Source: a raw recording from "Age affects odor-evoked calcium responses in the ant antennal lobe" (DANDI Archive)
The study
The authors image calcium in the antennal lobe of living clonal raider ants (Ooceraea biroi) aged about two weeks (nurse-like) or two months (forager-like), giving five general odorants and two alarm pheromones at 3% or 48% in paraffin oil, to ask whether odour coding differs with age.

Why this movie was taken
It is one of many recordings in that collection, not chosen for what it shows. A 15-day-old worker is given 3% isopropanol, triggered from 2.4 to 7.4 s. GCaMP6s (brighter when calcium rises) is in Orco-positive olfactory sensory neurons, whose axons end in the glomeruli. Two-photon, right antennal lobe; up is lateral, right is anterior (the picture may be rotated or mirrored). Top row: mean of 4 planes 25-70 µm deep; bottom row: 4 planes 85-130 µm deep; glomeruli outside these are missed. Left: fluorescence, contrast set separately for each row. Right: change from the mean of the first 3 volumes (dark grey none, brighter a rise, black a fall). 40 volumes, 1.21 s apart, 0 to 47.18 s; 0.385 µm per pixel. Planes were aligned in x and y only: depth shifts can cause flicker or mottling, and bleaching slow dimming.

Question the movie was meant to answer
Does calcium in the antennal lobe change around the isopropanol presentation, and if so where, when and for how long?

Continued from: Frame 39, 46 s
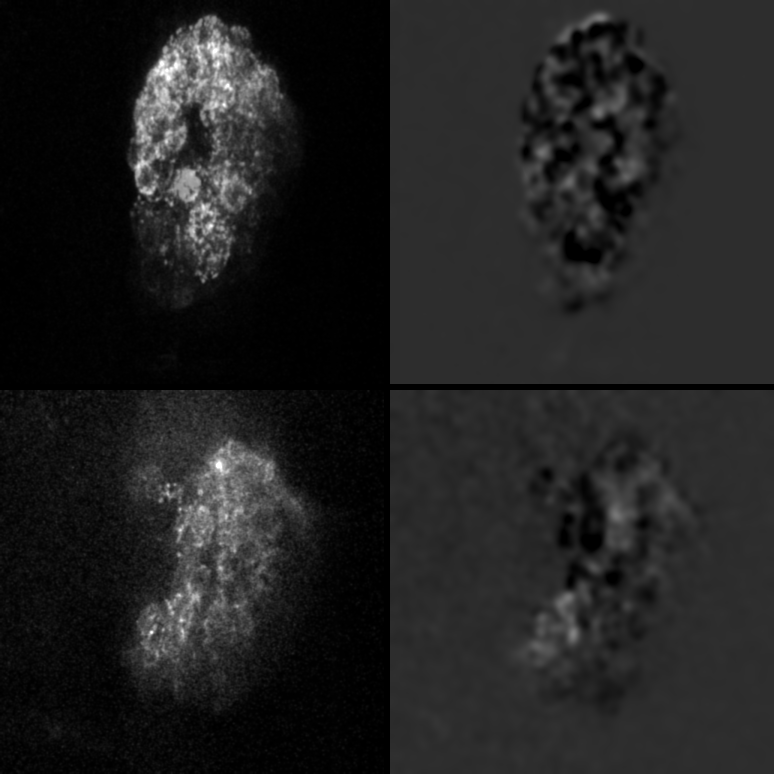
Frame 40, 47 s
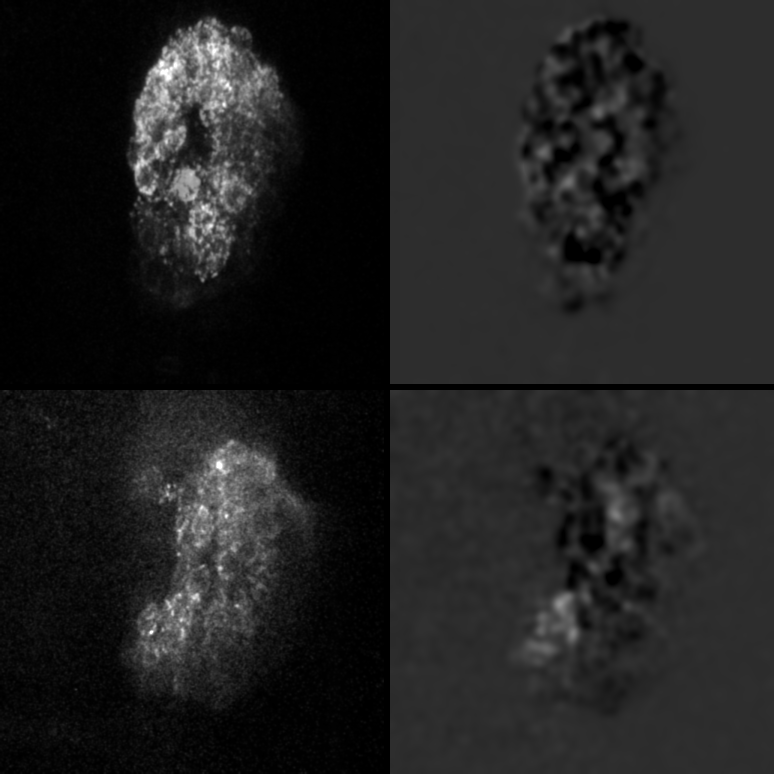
The lobe ends the recording with most of its odour-period signal gone but its tissue not quite where it started, almost 40 s after the odour command ended. The original deep cluster holds at about 10% above baseline and the round spot at about 35%, now as a small rounded outline. The dark patch just posterior to them shrinks toward its medial end and part of the medial group brightens. Small changes of both signs at neighbouring sites, long after odour, fit slight movement better than renewed firing. The shallow terminals keep the same coarse dark patches, so the depth offset probably persists.

For the original question, calcium probably rose in two places. Shallow lateral terminals rose by 4.8 s, peaked at 6.0-7.3 s and were back near baseline by 14.5 s. Deep terminals, clearest in the lateral cluster, also rose by 4.8 s, peaked at about 11-12 s and declined over the rest of the recording. A second recording of this ant given isopropanol shows a similar shallow rise at the same time, but its deep rise comes later, mainly after 8 s. A paraffin-oil control is still needed to separate odour from air flow and movement.

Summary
Orco-positive sensory neurons carry odour signals from the antenna to glomeruli in the antennal lobe, and GCaMP6s in their terminals reports that input. At rest (0 s), shallow terminals formed rings and granular masses around a dark gap, while deeper ones were dimmer. Two responses probably began by 4.8 s, while isopropanol was on. Shallow lateral terminals, most clearly on the posterior side, rose about 20%, peaked near 35% at 6.0-7.3 s, and were back near baseline by 14.5 s. A compact deep lateral cluster rose about 45% by 4.8 s and kept brightening to about twice its resting level at 10.9 s. Deep medial patches rose more diffusely.

A round spot beside the deep cluster became distinct between 9.7 and 10.9 s. The pair then declined gradually: the cluster was at about half its peak by 28 s and near 10% above baseline at 47 s. Meanwhile, glomerular outlines changed and shallow dark patches came and went from about 2.4 s to the end, so tissue moving in depth altered the picture throughout.

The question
Yes, probably, in two places with different durations. Shallow lateral terminals responded from about 4.8 s to about 12 s, close to the odour itself. Later volumes with nearly the same shallow glomerular pattern lack this rise, so movement does not explain it well. It recurs at the same time in another recording of this ant given isopropanol, but not in one given 3-hexanone, which raised other shallow glomeruli instead. Recordings from two other ants given isopropanol show no equally clear rise.

The deep lateral terminals responded from 4.8 s, peaked after odour and faded over more than 30 s. They stayed bright at 14.5 and 18.2 s, when the shallow lobe briefly resembled its starting arrangement. In the same ant, the much stronger deep response to 3-hexanone also took about 12 s after its peak to halve, so a slow decline alone does not argue against calcium. The deep time course is less secure: in the repeat isopropanol recording the deep rise came mainly after 8 s, glomerular outlines changed here, and bleaching is uncorrected. A paraffin-oil control is missing.

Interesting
1. The same odour gave a brief shallow rise and a long deep one (peaks at 6-7 s and about 11-12 s). Different receptor types may stop firing at different rates; in fruit flies, some responses in Orco-positive axons outlast the odour (PMC5960692). Movement in depth could instead stretch the deep signal. Repeated odour and oil trials with a calcium-insensitive reference fluorophore, or antennal recordings, would test this.

2. Tissue movement began around the trigger, when the shallow medial dark patch appeared (by 2.4 s). The ant may have moved its antennae or muscles in response to odour or airflow. Other recordings also shift early, so settling after scanning starts is equally possible. Filming the antennae and muscles during odour, air-only and no-stimulus trials would test this.

3. Some shallow glomeruli appear as rings, while one beside the dark gap looks filled (0, 47 s). Their sensory axons may end at the rim or throughout the core, perhaps reflecting different wiring. The contrast is clear, but optical sections can cut a rim differently. High-resolution stacks with a synaptic marker would test this.

